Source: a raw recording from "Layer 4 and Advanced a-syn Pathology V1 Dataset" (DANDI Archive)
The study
Alpha-synuclein preformed fibrils, which seed Lewy-like aggregates, were injected into mouse primary visual cortex (V1), and neuronal calcium was imaged there in vivo months later. The files do not say which mice got fibrils and which, if any, were controls.

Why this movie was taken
It is one of many runs, spontaneous or visually stimulated, collected to follow V1 activity. Here: live Thy1-jRGECO1a mouse 1127, 13 months after injection, run labelled DG (read as drifting gratings); stimulus times are not stored. Two-photon imaging of jRGECO1a, a red calcium indicator in excitatory neurons that brightens when they fire; it does not label aggregates. Left: fluorescence, fixed contrast. Right: same field, dF/F above each pixel's 30th percentile, 0% (black) to +24% (white); fine speckle is noise, embossed edges are tissue motion, dim pixels are damped. The 59.6 s excerpt (raw frames 738-1337 of 1500, 10 Hz) has 150 frames, 0.4 s apart, each averaging 4 raw frames, with further smoothing in time and space, so brief events are blurred. Frames are rigidly aligned (shifts up to 3 px); bleaching is uncorrected. Scale not recorded; the view may be rotated or mirrored.

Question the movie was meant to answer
What calcium activity, if any, do V1 neurons show during the visual stimulation run, where and when?

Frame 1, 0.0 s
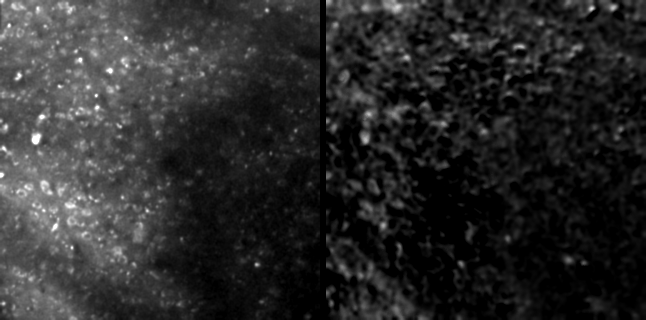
This is a patch of living mouse V1 in which excitatory neurons carry jRGECO1a. When a neuron fires, calcium enters through voltage-gated channels, binds the sensor and brightens the soma, then is pumped out over roughly a second. In healthy V1, many such cells prefer particular grating orientations and directions, so a drifting grating should recruit scattered subsets, with running and arousal adding shared fluctuations. The experiment asks whether that activity is present 13 months after injection. Alpha-synuclein aggregates can disturb synapses and excitability, but this mouse's treatment is unknown and aggregates are unlabelled.

Many somata appear as small rings, as expected for sensor held in cytoplasm and largely excluded from the nucleus. A few are filled and very bright, perhaps through high resting calcium or heavy expression. The compact puncta may be lysosomal sensor, common with jRGECO1a, or lipofuscin in this aged cortex. The broad dim zone probably lies beneath a vessel or out of the cell layer; it need not mean neuron loss.

Activity is low now: in the close-up, a few soma-sized patches sit modestly above baseline, with no population-wide response. They could be weak firing or decaying transients; the crescent edges in the upper tissue fit motion, so one frame cannot decide.

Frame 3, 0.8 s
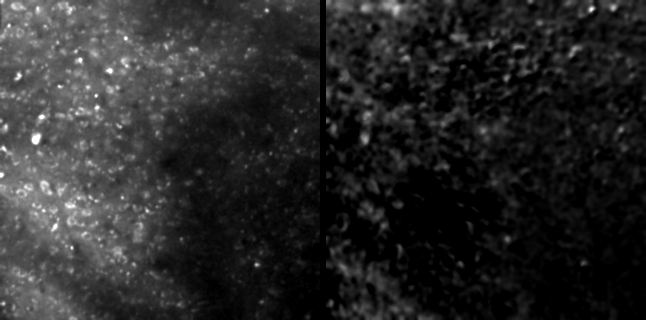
No neuron fires a clear new burst over this interval; the patch settles slightly as earlier signals clear. One soma in the dim zone and one at the tissue's left edge begin weakly raised and fall to baseline by 0.8 s, the pace expected when calcium is pumped out after spiking. The faint elevation between and across cells weakens too, most visibly in the left half of the field. That could be calcium clearing from the dendrites and axons of the neuropil after the same earlier activity, but a small shift in focal depth would dim many structures together in the same way.

The brightest filled cell and its smaller neighbour stay modestly above baseline throughout. A single brief jRGECO1a transient should fade noticeably in this time, so their signal suggests sustained firing, slow calcium clearance or a steady offset. The filled cell's signal turns into a crescent at 0.4 s and then fills in again, which favours tissue motion as part of its change. With no stimulus times, this quiet cannot be read as a failure to respond to gratings.

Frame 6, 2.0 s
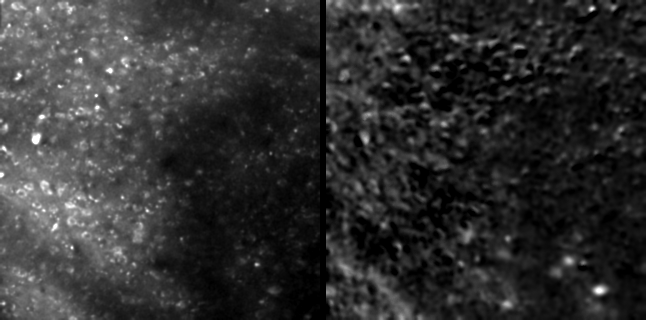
A small group of neurons starts firing, the first convincing activity in this excerpt. At 1.2 s their sites in the lower part of the dim zone are near baseline; by 1.6 s several soma-sized patches have risen, and at 2.0 s they are brighter still. The strongest is now faintly visible in the fluorescence itself, with a weaker pair nearby. These signals fill whole soma-sized areas and grow in place, so calcium entry during spiking explains them better than motion. A continuing rise suggests repeated spikes, though smoothing blurs the onset. The dim zone therefore contains responsive neurons, supporting the earlier caution about neuron loss.

Their near-synchrony could reflect shared grating drive or a local spontaneous event. Neuropil across the left half also recovers slightly, perhaps from shared input or a focal shift. The brightest filled cell now has a dark flank, weakening the earlier case for sustained firing there.

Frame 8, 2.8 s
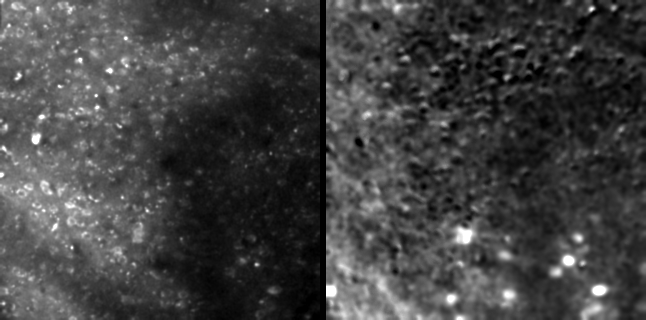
More neurons join the firing, so the small group is now a distributed ensemble. A large soma-sized patch at the border of the dim zone, only faint at 2.0 s, jumps by 2.4 s and stays bright, as does a cell at the tissue's left edge. Others near the lower edge build more gradually to 2.8 s. The earliest strong responder is at the ceiling of the dF/F display, but its fluorescence shows that it has roughly doubled in brightness, as expected from a train of spikes rather than one. These staggered onsets with persistent signals suggest overlapping spike trains rather than one shared spike, although slow calcium clearance and smoothing also prolong them.

Neuropil brightens across much of the left and lower tissue, probably as dendrites and axons carry shared input or local output; a focal shift may contribute, since motion edges also weaken. Grating drive or an arousal-linked event could explain this. Most ringed somata in the brighter tissue show no comparable response, so recruitment is selective. The filled cell, with one dark flank, declines to about the level of the neuropil around it while its neighbours rise, so its earlier elevation was probably partly motion.

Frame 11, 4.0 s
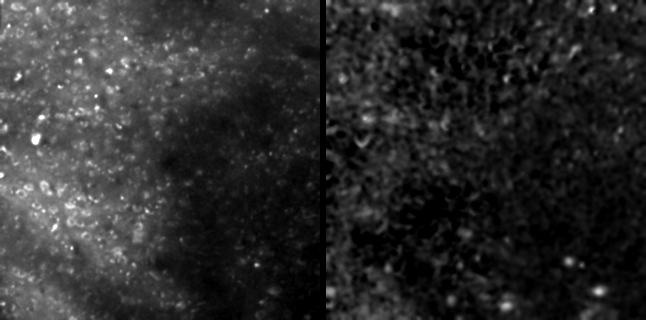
The ensemble stops firing as a group, and calcium is being cleared from most of its neurons. The large cell at the border of the dim zone falls from the display ceiling to barely above baseline by 4.0 s, while its weaker neighbours nearly vanish. Pumps and exchangers removing calcium, plus slow release from jRGECO1a, could produce this decline over about a second once spiking drops. Two strong responders in the dim zone stay clearly elevated, perhaps because they began higher or still fire occasionally. Near the lower edge, a soma-sized patch just beside a fading responder is brighter at 4.0 s than at 3.6 s, probably a neighbouring cell firing late.

Neuropil darkens too, most sharply after 3.2 s, as expected if shared input ends, whether from a grating or an arousal-linked event. Yet large areas now sit below baseline and the brightest filled cell shows a motion crescent, so tissue movement or a focal shift probably exaggerates the drop.

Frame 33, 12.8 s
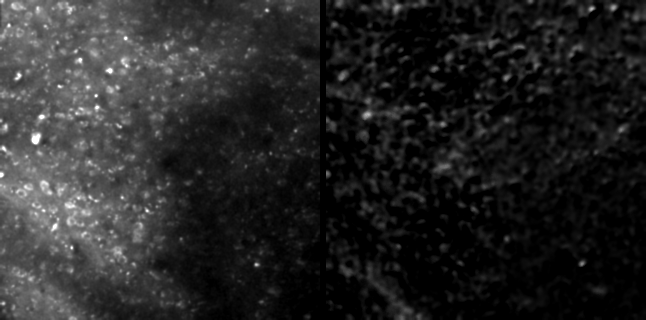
The ensemble fires twice more and falls quiet again, so this is a recurring response rather than a single event. A strong episode builds from 6.0 s and peaks at 6.8 s, about 4 s after the first. Both strong dim-zone responders, the cell at the tissue's left edge and one near the lower edge are bright together at or near the display ceiling, while the border cell joins at a lower level. Neuropil rises broadly with them, which favours shared input, and the border cell and neuropil have largely fallen by 8.0 s.

A weaker, longer episode follows. By 10.4 s the dim-zone responders and the left-edge cell are bright again, but only part of the border site brightens, weakly and briefly, near 10.0 s, so recruitment is only partly repeated. One dim-zone cell fades soon after 10.4 s, while the other and the left-edge cell stay raised to 11.2 s; by 12.8 s calcium is largely cleared from all three. Neuropil on the left peaks near 11.2 s and then darkens, though striping and embossed edges point to some motion.

Repeated gratings or a local spontaneous rhythm could explain this. The small spot left in the dim zone matches a constant punctum.

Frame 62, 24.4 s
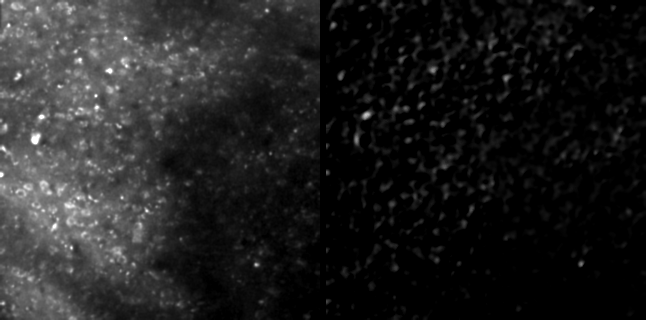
The ensemble fires in three more episodes, peaking near 14.8, 19 and 22.8 s, and is silent again by 24.4 s. The lower tissue thus re-engages many of the same neurons about every 4 s, with near-complete quiet between episodes.

The first two episodes come in two waves, at 13.6 and 14.8 s and again at 17.6 and about 19 s. The waves recruit different cells: one soma near the lower edge fires most at 17.6 s, while its neighbours and the left-edge cell respond mainly at 19 s. At the border site, one part brightens at 13.6 and 17.6 s and the other joins strongly in the second waves. Two adjacent neurons could do this, as could uneven signal within one cell. A grating's onset and offset, or separate volleys of input, could produce paired waves.

In the third episode the dim-zone responders stir faintly at 21.6 s and somata build together to 22.8 s, the border site weakly and as a ring, as expected for cytoplasmic calcium around a dim nucleus. Neuropil peaks with them, which fits shared input. By 24.0 s somata and neuropil have fallen together. Calcium clearance fits, but the filled cell's crescent switches sides, so movement probably sharpens the drop. The surviving dim-zone spot is the constant punctum.

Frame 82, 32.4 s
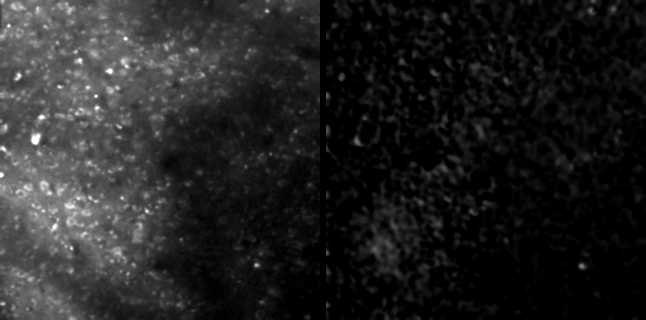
The lower-tissue ensemble fires in two more episodes, near 26-27 s and 31 s, and is quiet by 32.4 s. The first again has two waves, at 25.6 s and at 26.8-27.2 s. The border site takes part in both, this time mainly in the part that had lagged before, while the left-edge cell responds mostly in the second wave. One lower-edge soma instead favours the first wave, so individual neurons keep their own timing within the shared response.

In the second episode dim-zone somata rise from 30.0 s. The border cell, faint at 30.4 s, nears the display ceiling by 30.8 s. Its recruitment is graded from episode to episode, perhaps because its input does not always drive it to the same number of spikes.

Neuropil in the lower tissue is slightly raised by 29.6 s and spreads to a broad peak at 30.8-31.2 s together with the somata, which favours shared input over local output alone.

Somata and neuropil collapse together by 32.0 s as calcium clears. The filled cell's crescent keeps its side, so sideways motion explains little of this; a focal shift could still contribute. The diffuse lower patch left at 32.4 s resembles the one at 28.4 s, so it need not be decaying activity.

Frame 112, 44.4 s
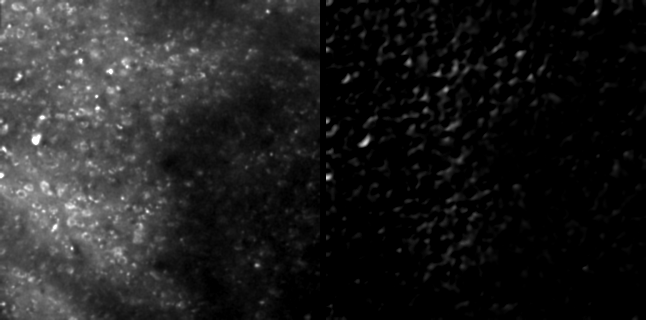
The lower ensemble fires strongly twice, near 34.8 and 39 s, then much more weakly near 43.2 s, keeping a spacing of about 4 s. At 34.4-34.8 s the dim-zone somata, the left-edge cell and the border cell are all bright, with neuropil raised beneath them. At 38.4-39.2 s the dim-zone cells and left-edge cell reach or approach the display ceiling and the border cell joins, but the tissue shifts sideways as this episode begins. Embossed edges spread through the upper tissue, so movement distorts the shapes there without explaining whole somata filling in.

The third episode is partial. Somata are silent by 40.4-40.8 s, stir at 42.4-42.8 s and brighten modestly by 43.2 s; none reaches the display ceiling and the large border neuron shows no clear rise. Neuropil across the lower left brightens in step, and both collapse by 44.0 s. Fewer spikes or weaker input could explain this, and so could a focal shift, since the tissue moves repeatedly from 38 s; bleaching alone would not weaken one episode so suddenly.

A bright spot at the left edge appears with the tissue shift and persists between episodes. It is a constantly bright structure higher in the tissue than the left-edge cell, which responds separately at 43.2 s.

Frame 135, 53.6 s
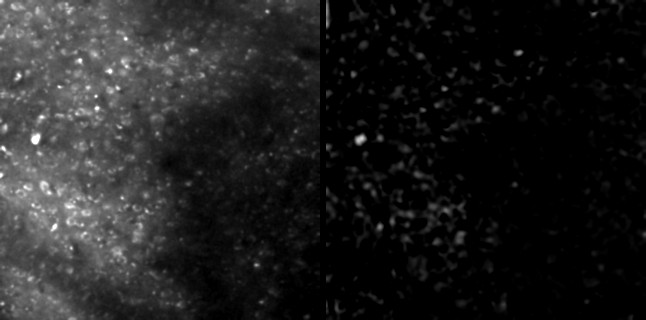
The lower-tissue ensemble fires at 46.8 s and again at about 51 s, and is quiet by 52.8 s. The first episode restores much of the strength missing at 43 s: one dim-zone soma and the left-edge cell reach the display ceiling and a second dim-zone soma is nearly as bright, while the border cell rises only weakly, peaking at 47.2 s. So the same drive does not recruit each neuron equally on every repeat.

The tissue is silent at 49.6-50.0 s. By 50.4 s nearby neuropil and one edge of the border cell rise, and at 50.8 s that cell is near the display ceiling, now outpacing the dim-zone somata, which brighten moderately and peak at 51.2-51.6 s. Neuropil is raised across the left and lower tissue, a breadth that again fits shared input, from a grating or arousal.

The border cell drops steeply by 51.6 s while the dim-zone somata stay bright, then fade through 52.0 s. Calcium clearance suits their decline, but the border cell's drop is probably sharpened by movement, since fluorescence smears then.

From 52.0 s the filled cell and many constant puncta brighten together and remain raised at 53.6 s. A settled focal or lateral shift explains this better than new firing, and the border cell's weak residual is equally ambiguous.

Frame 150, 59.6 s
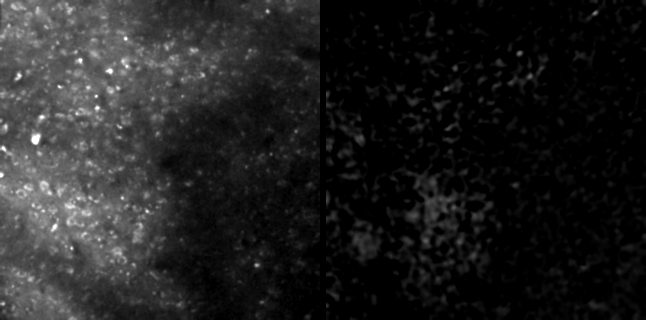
The lower-tissue ensemble fires once more, weakly, and then shows only a trace of activity as the excerpt ends. At 54.8-55.2 s both dim-zone responders, their neighbours and the left-edge cell brighten together below the display ceiling and fade by 56.0 s, about 4 s after the previous episode. Fluorescence smears briefly at 54.4 s, so movement may lower these signals, but blur would not brighten whole somata in place. The border neuron takes no clear part, and its residual fades through 55.6 s. The filled cell, raised at 53.6 s, fades by 58.4 s while remaining bright in fluorescence, consistent with the earlier shift relaxing.

Near 58.8 s, again at the expected interval, the left-edge cell rises moderately and a dim-zone soma follows faintly at 59.2 s; the strongest responders stay nearly dark. A diffuse elevation grows beside the dim zone from 58.4 s, with a smaller patch nearer the left edge, and both persist to 59.6 s. Calcium in dendrites and axons could produce this if shared input arrives without driving most somata to fire, but similar patches lay between earlier episodes, and a focal shift remains possible.

Over the excerpt, lower V1 repeatedly engages an overlapping set of neurons. Without stimulus times, direct proof that gratings drive it is lacking, and no effect of pathology can be inferred.

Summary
In this patch of V1, a subset of excitatory neurons fires in repeated bouts. Each bout lets calcium in through voltage-gated channels, brightening jRGECO1a for about a second or two before calcium is cleared and the sensor unbinds. The patch is quiet at 0.8-1.2 s. By 2.8 s scattered somata in the lower dim zone, a soma-sized site at its border and the lower neuropil are active, then fade by 4.0 s. Further episodes peak near 6.8, 10.4, 14.8, 19, 22.8, 27, 31, 34.8, 39, 46.8 and 51 s, with weaker ones near 43.2 and 54.8 s and a trace near 58.8 s. The spacing is 4.0 s throughout. Some episodes have two waves about 1.2-1.6 s apart, led by different cells. Response strength varies and falls late, when the tissue moves more and the signal has bleached slightly. Shared, recurring input is the likeliest driver. Movement and focal shifts explain much of the upper-tissue texture and the filled cell's changes.

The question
Partly answered. V1 neurons do show calcium activity: clear, selective, recurring responses in the lower dim zone and at its border, with broader neuropil signals. The 2.8 s frame shows this best, against quiet frames at 12.8, 24.4 and 44.4 s. The 4.0 s rhythm makes periodic grating presentation the likeliest cause. The same rhythm appears in another grating run from this mouse and in runs from two other mice, but not in spontaneous runs from this mouse and another, and tissue displacement here does not follow it. Without stimulus times this is strong but indirect evidence, and the spontaneous runs were recorded a month earlier. The strongest dim-zone cell roughly doubles its fluorescence at 2.8 s; exact sizes are uncertain because the dark level is estimated and signals are smoothed. Orientation tuning cannot be measured. Nothing here shows whether pathology changes activity.

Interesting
1. Regular timing with variable strength. The 4 s beat holds from start to end, yet the border site ranges from near the display ceiling to no clear response. The pattern across cells does not repeat at 16 s, so a short cycle of grating directions is not evident; randomised directions, arousal, adaptation or focal shifts could vary the gain. Confidence is high for the rhythm, low for what varies the strength. Test it with logged stimuli, blank-screen runs, and running and pupil records.

2. The border "neuron" may be two cells. One part leads at 10.0, 13.6 and 17.6 s, the other dominates at 25.6 and 26.8 s, while the tissue sits in nearly the same position. At 34.8, 38.8 and 50.8 s the balance follows tissue shifts, so those episodes do not help. Adjacent neurons with different tuning could do this, as could uneven signal within one cell. Confidence is moderate; test with higher magnification and unsmoothed, motion-corrected traces.

3. Responses cluster in dim lower tissue. The 4 s modulation is about 6% there, against 1% in the bright upper tissue, where most somata show no convincing transients. Retinotopy, imaging depth, high sensor baseline (jRGECO1a trapped in lysosomes adds calcium-independent background, PMC4846379, PMC6181368) or impaired cells could explain this. Confidence is high for the pattern, low for any cause. Test with retinotopic mapping, several depths, and later phospho-synuclein staining matched to these cells.

